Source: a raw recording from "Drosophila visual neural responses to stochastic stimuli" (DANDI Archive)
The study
The authors altered ion channel expression in single cell types of the fly motion-detection circuit and imaged neurons while living flies viewed visual stimuli. T4 cells prefer moving light edges and T5 cells dark edges.

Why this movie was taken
It is one of many recordings, not chosen for what it shows, and may be uneventful. Going by its label (T4T5_GC6f_SloRNAi), this female is a genetic control carrying the slowpoke (potassium channel) RNAi transgene with no target cell type. T4 and T5 neurons in the optic lobe express GCaMP6f, brighter when calcium rises. Left: fluorescence, fixed contrast. Right: dF/F against each pixel's 25th percentile in this clip, -100% black to +983% white, so mid-grey is not zero. The clip covers the first 59.69 s of a longer recording; 4 raw frames are averaged per frame, about 0.31 s apart if the stated 13 Hz is right (the series header says 3 Hz). Frames appear already motion-corrected; 183 raw frames were shifted back, so black margins and jumps can be artefacts. Horizontal stripes or uniform flicker are probably stray stimulus light. Stimulus content and timing, scale and orientation are not given; no structure is labelled.

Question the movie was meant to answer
How does calcium in T4 and T5 neurons behave over time in this control fly during a visual stimulus session?

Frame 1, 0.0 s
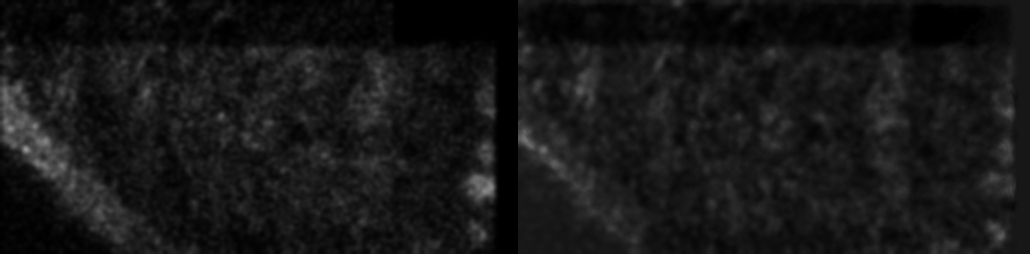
T4 and T5 neurons are where the fly's visual system first computes the direction of motion. T4 dendrites lie in the innermost medulla layer and T5 dendrites in the outer lobula. Each cell combines inputs from neighbouring visual columns that differ in timing and sign, so motion one way depolarises it, calcium enters, and GCaMP6f brightens. Their axons end in the four lobula plate layers, sorted by preferred direction. Slowpoke is a calcium-activated potassium channel that helps repolarise neurons. With no cell type driving the RNAi here, it should remain at normal levels, so this fly provides a reference for how the intact circuit responds.

At the start, T4/T5 calcium appears low. The dense oblique band at one corner and the compact spots at the opposite margin carry the most GCaMP6f signal, while the broad neuropil between them is dim, with faint streaks. The band is probably packed T4/T5 processes, and the spots could be terminals or cell bodies; the frame cannot settle which. In dF/F most tissue stays near the dark grey of baseline, with modest elevations along the band's edge and in a few streaks, so the band's brightness largely reflects dense indicator rather than strong activity. The blank strip along one border comes from frame shifting.

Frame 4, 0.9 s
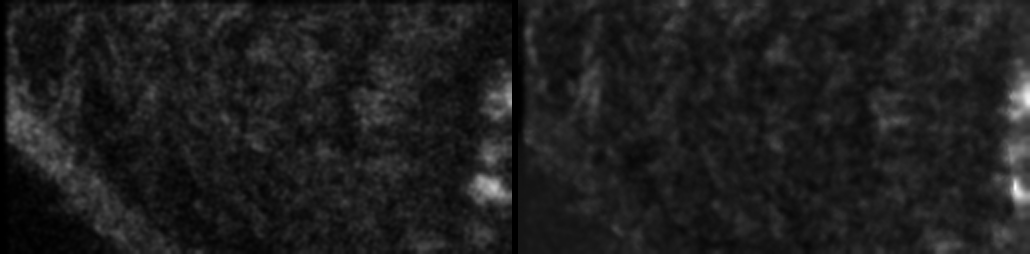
T4/T5 calcium does not clearly rise in this first second; in the band it is probably settling. The oblique band was brightest at 0.3 s and had lost about a third of its GCaMP6f signal by 0.9 s, and it dimmed across most of its width rather than only along its edge. It remains above its starting dF/F trend in places even when the tissue is aligned at 0.9 s. This fits calcium left over from a response that began before the clip and is now being cleared. A focal change could contribute, because the recording was strongly displaced at 0.3 and 0.6 s.

The strongest apparent response, in the compact spots at the margin, is probably not a calcium burst: their raw fluorescence is similar to the start, and they lie where frame shifting repeatedly blanks the tissue, so a low baseline can inflate dF/F.

A weakly elevated signal persists in an oblique streak near the band and in a patch toward the spots. These could be T4/T5 neurites or terminals with lingering calcium, since GCaMP6f decays over a few hundred milliseconds. No stimulus-locked response can be identified.

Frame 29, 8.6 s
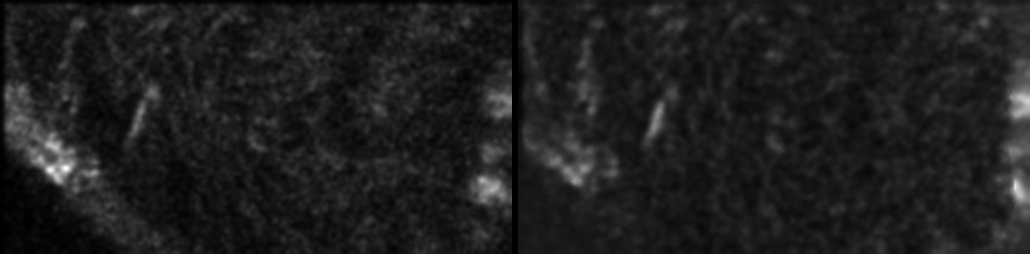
A small group of T4/T5 processes now shows the first convincing calcium rise. The band had settled by about 1.5 s and stayed at its resting level until 7.4 s. Then, between 7.7 and 8.3 s, GCaMP6f brightened sharply in one patch of it, in both raw fluorescence and dF/F, while the rest of the band changed far less. A shift in focus should have changed more of the band, so real calcium entry is the better explanation.

T4/T5 layers map visual space, so a local patch probably means neurons viewing one part of the scene were depolarised, perhaps by an edge moving in their preferred direction. Spontaneous activity remains possible without stimulus timing. The patch's mesh of bright processes around dark gaps fits dense arbors, but cannot separate dendrites from terminals.

A separate thin neurite deeper in the tissue also lit up within this interval. It may belong to the same cells, though no connection is visible. The marginal spots did not join in, supporting their steady brightness as non-responsive.

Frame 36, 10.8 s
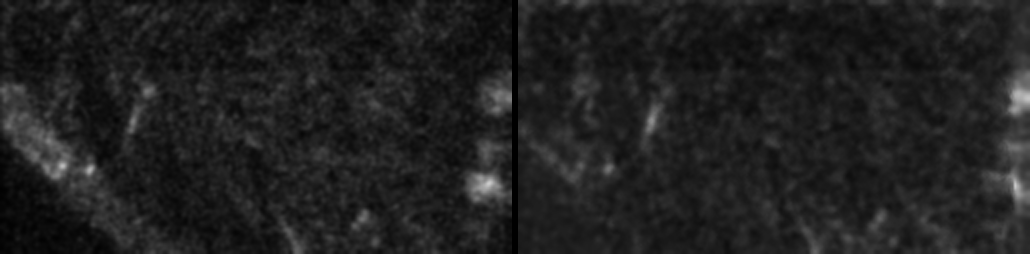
The responding T4/T5 processes are returning toward rest, and activity may be starting elsewhere. GCaMP6f in the band patch stayed high until about 9.5 s, then lost more than half its dF/F over the next 1.3 s while the neighbouring, less active stretch of band changed little. That local rise, plateau and fall supports a calcium response over a focal shift. The fall outlasts GCaMP6f's usual decay of a few hundred milliseconds, so excitation probably tapered or ended at different times in different cells as calcium was cleared. Consistent with that, one compact spot beside the patch still glows after most of the mesh has dimmed.

A clue to the cause appears in the background. From about 9 s, light rises evenly over the field, including where there is no tissue, so it is probably stray light from a screen that is getting brighter, as when a bright edge moves across it. The patch may therefore be an early response to that edge.

The thin neurite also remains bright in dF/F. By 10.8 s, another neurite and a small spot have brightened beyond the patch. They could be cells viewing another part of the scene, but after a single frame, tissue movement cannot be excluded.

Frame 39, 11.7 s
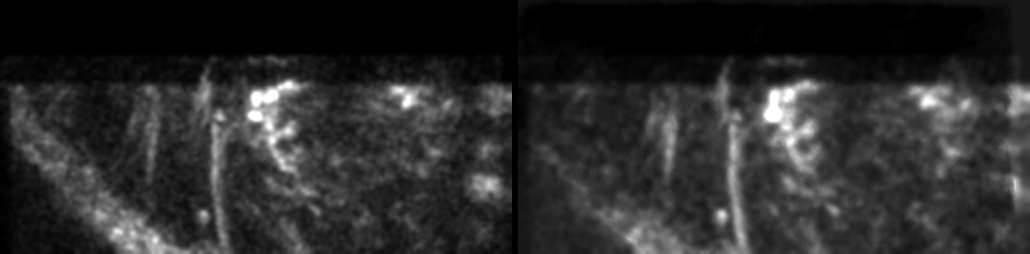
A wave of calcium activity now passes through the T4/T5 population, much stronger than the earlier patch response. The neurite beginning to brighten at 10.8 s is strongly lit by 11.1 s, so that was probably real activity. A chain of bead-like processes near its end also lights up. By 11.4 s a neighbouring neurite closer to the band's earlier patch has joined in. By 11.7 s the first neurite and its nearby beads have faded, while beads farther along the chain are brightest, a third neurite glows, and the previously quiet stretch of band brightens.

This ordered handover fits an edge sweeping across the retinotopic map, exciting successive columns. The stray background light is still climbing through it, so the edge was probably a bright one, which in other work drives T4 rather than T5 (PMC5582866). The neurites are probably axons from dendrites in the band, with the beads as lobula plate terminals, though full continuity is not visible. A separate cluster deeper in the neuropil, lit at 11.7 s, could be another terminal layer.

Large alignment jumps occur here, so focus may contribute, but the marginal spots stay in place at similar brightness, favouring neural activity.

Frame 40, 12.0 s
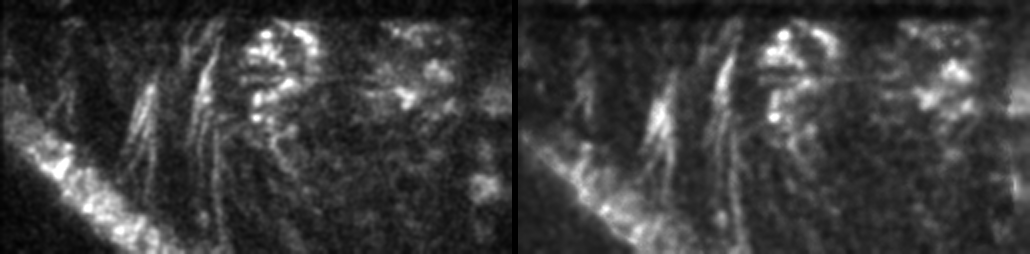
The calcium wave has moved on through the T4/T5 array and recruited more of it. Much of the band is now lit toward its far end, where it was dim 0.3 s earlier. The neurite that dominated at 11.7 s has faded to a thin trace, while two neighbours have brightened. One of them fans into fine strands toward the band, as a bundle of axons from adjacent cells would, which supports the link between band and beads.

The beads, probably lobula plate terminals, show a similar handover: those at the near end of the chain dim while others form a bright, ring-like group at its far end. Part of that group lay in the blanked margin before, so its sudden appearance overstates the change. The deeper cluster, which was not blanked, also grows, consistent with a second set of terminals becoming active.

Together, these parallel shifts fit an edge crossing successive columns, though spatially varied input could also produce them. Tissue movement adds uncertainty about individual neurites.

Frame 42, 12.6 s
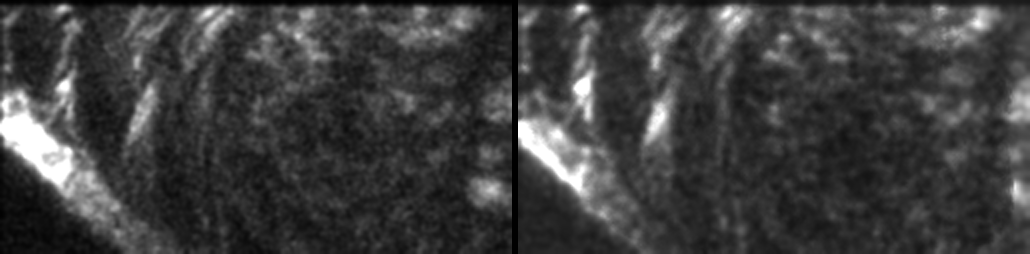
The calcium wave has reached the far stretch of the T4/T5 band, while the cells it excited earlier recover. By 12.3 s this stretch, only faintly lit at 12.0 s, saturates the fixed GCaMP6f scale, so its true peak is hidden. The adjoining stretch dims, leaving a fairly sharp border that suggests neighbouring groups of columns being driven in turn.

The neurites, probably axons, follow the same order. The one beside the bead chain fades by 12.3 s, the next stays bright before weakening, and those nearest the newly active band strengthen through 12.6 s. This continued progression strengthens the moving-edge explanation, though stimulus timing is unknown.

The beads and deeper cluster lose most of their signal, consistent with calcium clearance in terminals of cells already passed. Terminals of the newly active cells may lie outside the field; bright processes at its border were partly blanked at 12.0 s, so their onset is uncertain. The marginal spots change little, arguing against a general focal shift.

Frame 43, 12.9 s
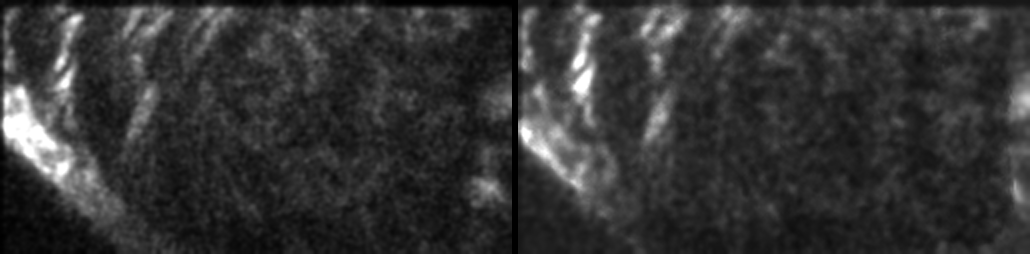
Calcium is now falling across most of the responding T4/T5 population, while one group of neurites nearest the far stretch of band is still rising. The band's dF/F drops by roughly a fifth to a third within 0.3 s, most in the stretch lit earlier and least at its far end, which stays close to the display limit in raw GCaMP6f. So the front of recovery follows the same order as the front of activation, as expected if an edge released successive columns one after another. The next neurites along and the remaining bead signal also fade, consistent with the wave having passed.

In the rising group, a second segment lights beside the one already bright, with a thin dark gap between them, so these are probably adjacent processes of neighbouring cells. If they are axons of the band's cells, their calcium outlasts that in the dendrites; they could equally belong to cells excited later. A small tissue shift may contribute, but does not easily explain opposite changes in neighbouring structures.

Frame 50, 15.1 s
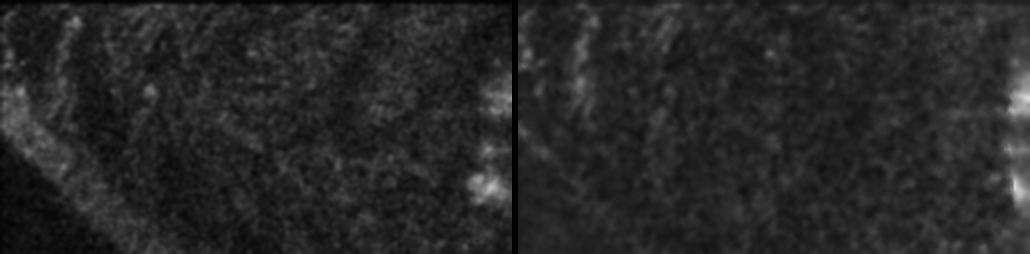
The T4/T5 population is returning to rest, and no new group joins, so the wave has probably left the part of visual space these cells view. The band fades along its whole active length, fastest up to about 14.2 s, and is near baseline in dF/F by 14.5 s. Its far end needed about 0.6 s to lose half its signal and well over a second to recover fully, which fits input ending while pumps and exchangers clear calcium.

The stray background light behaves differently: it rose through the wave and has now levelled off at a raised value while the cells go quiet. These neurons therefore appear to respond to the passage of the edge rather than to a bright scene as such, as motion detectors should.

The last-recruited neurites stop rising and begin to fade by 13.5 s, but remain modestly elevated in dF/F at 15.1 s, after the band has nearly recovered. If they are axons, calcium may clear more slowly there, or they may have been excited later.

The marginal spots reappear as tissue alignment recovers, so their brightening is probably not a response.

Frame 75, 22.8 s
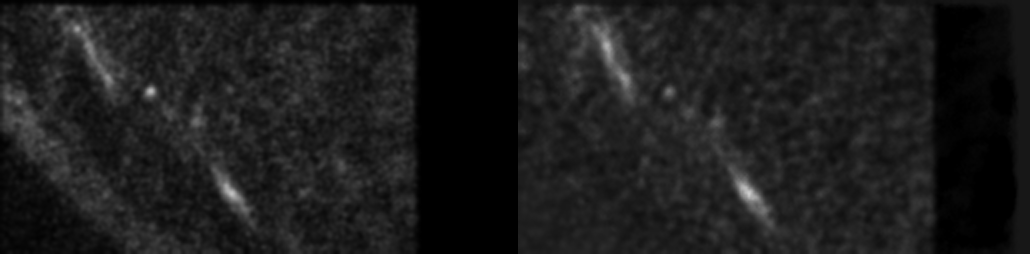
The T4/T5 population rested for more than five seconds, then a different set of processes became active. Through 19.1 s the band stayed near baseline and the last-recruited neurites faded unevenly, with no new wave. By 20.3 s a diffuse patch of neuropil near the marginal spots began to brighten. It grew until 22.2 s and had dropped by about half at 22.5 s, before blanking covered it, so it may be a weak, slow response of fine terminals. The stray background light, high since the first wave, starts to fall over the same seconds, as if the screen were now darkening.

By 22.8 s two slender segments light up strongly in GCaMP6f and dF/F, aligned end to end and roughly parallel to the band. They cross the course of the axons lit in the first wave, so they are probably a second family of axons. T5 axons, which reach the lobula plate from the lobula and not from the medulla, are the natural candidate, since T5 prefers dark edges (PMC5582866). The band does not join in.

A large alignment jump coincides with the segments, so focus may contribute; however, a small spot between them keeps its position, supporting good alignment there.

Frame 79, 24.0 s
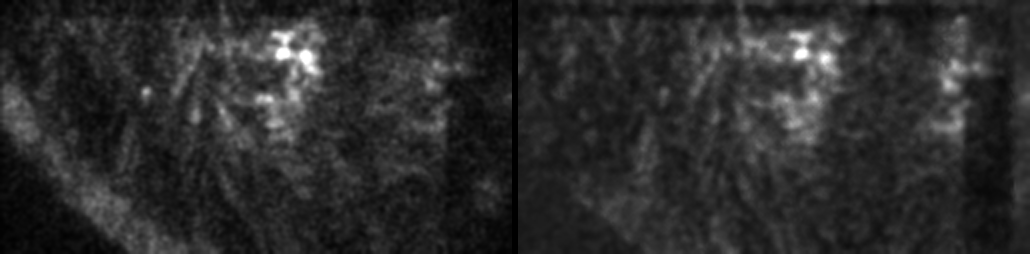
A second calcium wave is passing through the T4/T5 population, with an order resembling the first: neurites, then beads, then the deeper cluster. Between 22.8 and 23.1 s the two lit segments give way to a bundle of fine, overlapping strands, probably neighbouring axons, brightest by 23.4 s. As the bundle fades, adjacent beads, probably terminals, brighten from 23.4 s and form a ring-like mesh by 23.7 s. By 24.0 s the strongest beads lie farther along, in the direction taken by the first wave and at a similar depth in the neuropil, while the deeper cluster intensifies.

Two things differ from the first wave. The stray background light is falling, so a dark edge is probably sweeping the screen, and the band rises only modestly. Both fit T5 as the main responder here, with the band being the T4 dendrite layer of the medulla. The bundle also runs at a different angle from the first wave's axons, as T5 axons should.

Signals travel down such short axons in milliseconds, so steps of about 0.3 s probably reflect successive recruitment of different cells. Blanking hides when some beads and the deeper cluster first became active.

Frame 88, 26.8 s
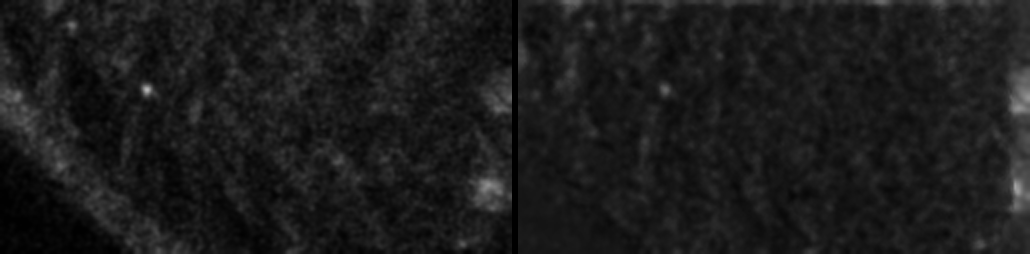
The second calcium wave is ending, and the T4/T5 population is returning to rest. The deeper cluster is almost gone by 24.6 s, and the remaining bead signal lies nearer the field border before fading by about 25.2 s. These probable terminals may have handed activity to neighbours beyond the border, but a focal change could also contribute, since a small reference spot disappears at 24.6 s and returns in place at 24.9 s.

As the beads fade, the far stretch of band is modestly bright from 24.0 to 24.6 s, and neurites close to it are lit through 24.9 s. The first wave also reached this stretch and these neurites late, so the similar order supports repeated, retinotopically sequenced input. This time the band never approaches saturation, as expected if it holds T4 dendrites and the passing edge was dark.

By 25.8 s only faint neurite signal remains, and by 26.8 s most of the tissue is near baseline. The stray background light reaches its low level at about the same time, so the response ended as the screen finished darkening. The marginal spots return with realignment, not as a new response.

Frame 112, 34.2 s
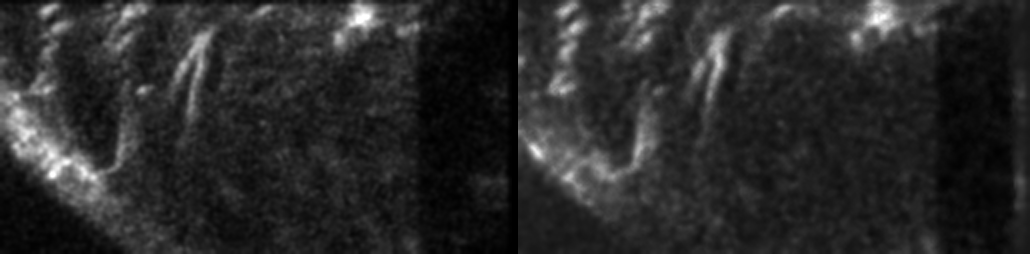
After about six seconds near rest, the T4/T5 population enters a third calcium episode, and it begins at the opposite end. Two rows of short, bead-like processes at the field border brighten first, modestly, by 32.9 s. The far stretch of band, last to light in the first wave, now leads at 33.2 s, and by 34.2 s activity has spread to the stretch next to it while the near end stays dim. By then GCaMP6f is also high in several neurites and in a cluster deeper in the neuropil.

The stray background light starts to climb again from about 33 s, as it did before the first wave. A second bright edge, moving the other way across the scene, would explain both the reversed order and the strong return of the band, which responded only modestly while the light was falling.

One lit neurite now joins the active band directly, turning sharply as it leaves. That strengthens the idea that these neurites are axons carrying signals from dendrites in the band, as T4 axons would from the medulla; the link to the beads, probably terminals, is still not traced.

A large alignment jump coincides again, and the small reference spot dims at 33.2 s, so focus may contribute. It keeps its position, and the patchy brightening within the band favours real calcium entry.

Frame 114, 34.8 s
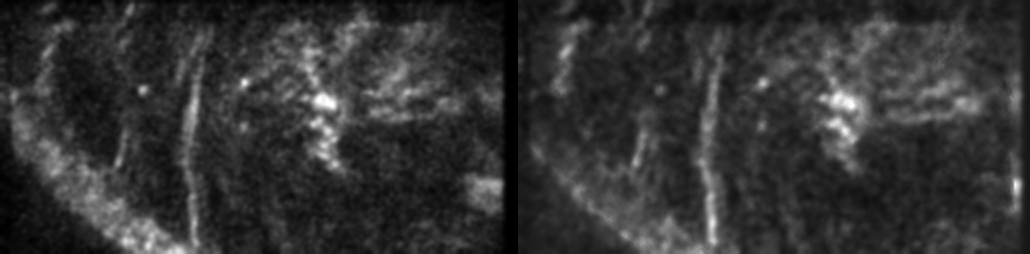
The third episode continues as a travelling calcium wave through the T4/T5 population, in the reverse order of the first. Activity in the band passes to its near end by 34.5 s, then dims along its length by 34.8 s; in the first wave the near end led and the far end was last. The kinked neurite fades as its part of the band recovers, while the next neurite lights along its length to where it meets the newly active band. That matched pairing is the best support yet that these are axons of cells with dendrites in the band. The axon stays bright as the band falls, as in the first wave.

The bead rows near the band also dim. In the deeper cluster, activity moves inward from the field border, again opposite to the first wave, and parallel strands beside it brighten. The brightest beads lie deeper in the neuropil than those of the first two waves. Lobula plate layers are sorted by preferred direction, so terminals in a different layer are what an edge moving the opposite way should excite.

The small reference spot barely moves after 34.5 s, so displacement cannot explain this handover. The stray light is still rising, which favours a moving bright edge.

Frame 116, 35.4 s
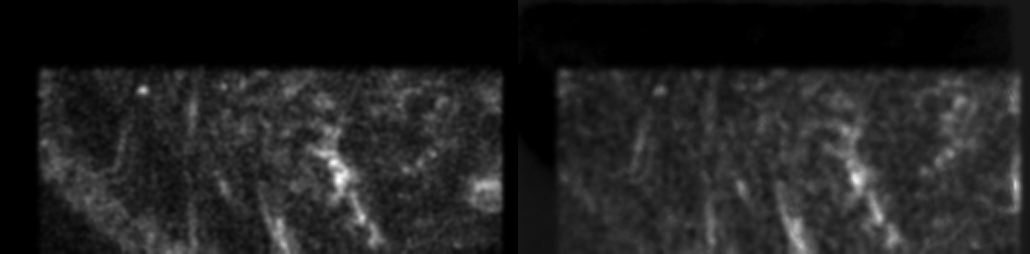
The third calcium wave moves on to another set of T4/T5 processes while the cells it excited earlier recover. By 35.1 s the band and the long axon joining it have dimmed sharply. Two neurites farther along, barely visible at 34.8 s, light up and then begin to fade by 35.4 s. The axons are again recruited in spatial order, as a moving edge would produce.

In the deeper cluster, activity keeps advancing away from the blanked border. The first beads dim, two arched groups peak at 35.1 s, and by 35.4 s the strongest bead lies at the inner end. A thin process nearly in line with it then brightens, roughly parallel to the neighbouring axons. It may be the axon feeding these probable terminals, though a small gap remains.

The parallel strands fade, leaving a faint arc of beads. A large tissue shift at 35.1 s may have changed focus, but the reference spot holds its position and the handover continues after the shift, favouring real calcium changes.

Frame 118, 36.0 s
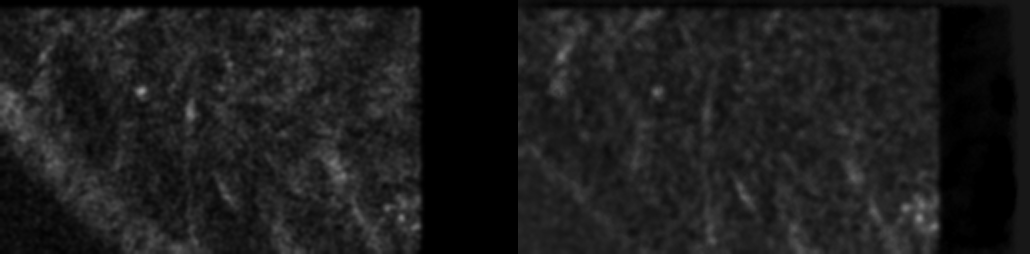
The third calcium wave is dying away in most of these T4/T5 processes, as expected when input ends and calcium is cleared. The deeper bead cluster and the process nearly in line with it dim by 35.7 s and are only faint by 36.0 s. The two late-recruited neurites fade over the same interval. A loss within about 0.6 s is close to GCaMP6f's own decay, so excitation of these cells probably stopped quickly. The visible band stays near baseline in dF/F, while the faint arc of beads fades before blanking hides it.

A new group of small beads near that process appears weakly at 35.7 s and brightens by 36.0 s as its neighbours fall. These may be terminals of the next cells recruited. A large tissue shift accompanies their rise, so a focal change remains possible, although the reference spot is back in place. The neurite beside the band was blanked earlier, so its reappearance gives no onset time.

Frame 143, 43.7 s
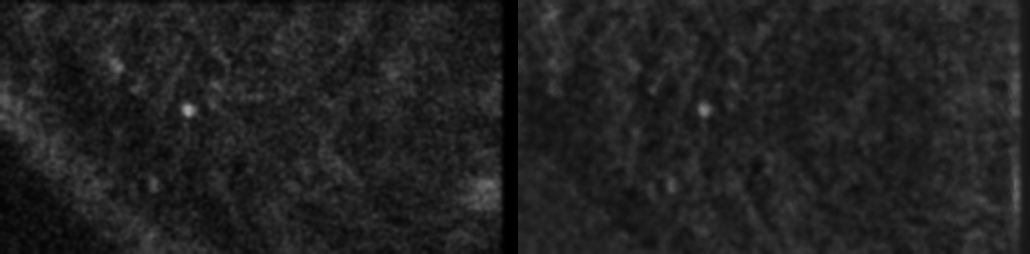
One more T4/T5 group becomes active, then the whole visible population returns to rest. The small beads rising at 36.0 s are nearly at baseline by 37.2 s while still in view at a similar alignment, so they probably had a brief calcium transient as terminals of the last cells recruited there.

Several oblique neurites at the field border, near one end of the band, begin to brighten at 36.6 s, peak at about 37.5–38.2 s at three to five times their earlier signal, and are back near baseline by about 39.7 s. They run like the axons that joined the band, so they are probably T4 axons, perhaps of cells reached last by the edge. The visible band stays dim, so their dendrites may lie outside this plane.

The imaging plane changes during this response. Between 37.2 and 37.8 s the reference spot used so far fades almost completely, while two other spots appear beside its old position and persist. Details from before and after therefore cannot be matched cell by cell. The neurites had already started to brighten before the change, which favours calcium for their onset.

No new group responds through 43.7 s, while the stray background light stays high. As after the first wave, a bright but unchanging scene does not keep these cells active. The marginal spots return with realignment only.

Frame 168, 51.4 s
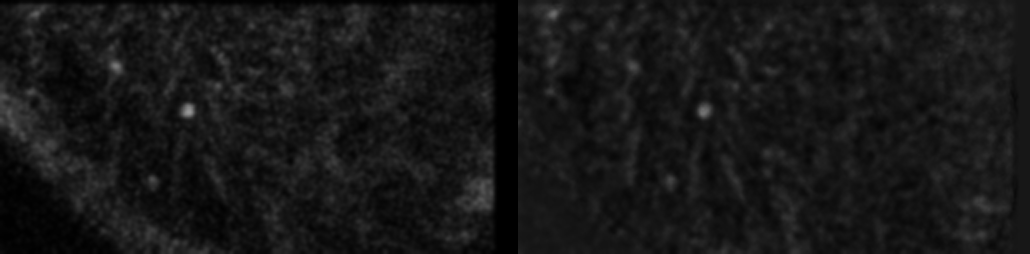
A fourth calcium episode passes through the T4/T5 population, which is back near rest by 48.9 s. Beads at the field border, probably terminals, brighten strongly by 46.2 s. Over the next second activity moves inward through the beads, in the direction taken by the third wave and opposite to the first two. By 47.4 s several parallel oblique neurites and a branched process deeper in the neuropil are the brightest structures. No blanking hid the beads' border until the wave had passed, so this handover is secure.

The stray background light falls through the episode, as it did in the second. Again the band rises only modestly, briefly, at 46.2–47.1 s, and the main neurites lie at the same crossing angle as the second wave's. A dark edge moving in the third wave's direction would explain all three features, with T5 axons and terminals carrying most of the signal. A few neurites running toward the band are lit at 46.5 s, so some T4 cells may respond too.

Alignment jumps follow the episode, but the neurites are dim at 48.9 s, favouring brief calcium entry followed by clearance. Episodes have begun roughly 10–13 s apart, alternating between rising and falling light. The population stays quiet through 51.4 s.

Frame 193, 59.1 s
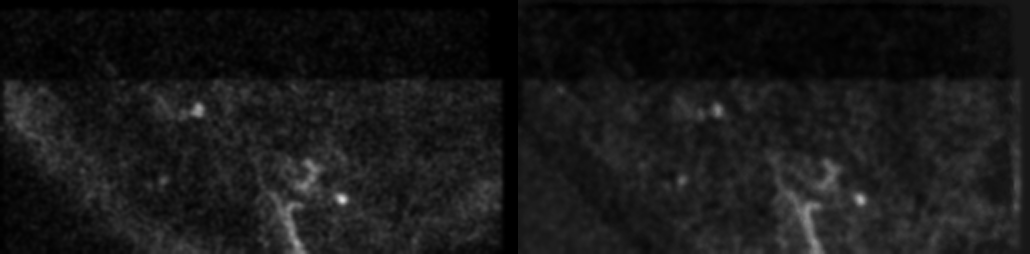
The T4/T5 population stays at rest for about ten seconds after the fourth episode, then a small group becomes active at 59.1 s. A branched neurite lights up in GCaMP6f and dF/F, with a curled process and a compact spot beside it. This resembles an axon with bouton-like terminals, though their continuity is not clear. The band stays near baseline, so any active dendrites are elsewhere or not yet reached.

The stray background light has been climbing again since about 57.5 s, as it did before the first and third waves. This group could therefore open a response to another bright edge, about 13 s after the fourth episode. It is seen at only one moment, during a large alignment jump, so a focal change could have revealed the neurite. The reference spot that has been visible since the change of plane persists, slightly displaced, which argues only partly against that.

Between 54.8 and 56.0 s two spots near the reference brightened, one about twofold, while the reference dipped and then returned to its usual range. All moved sideways a little, without change in their surroundings. A brief focal change is likelier than a wave.

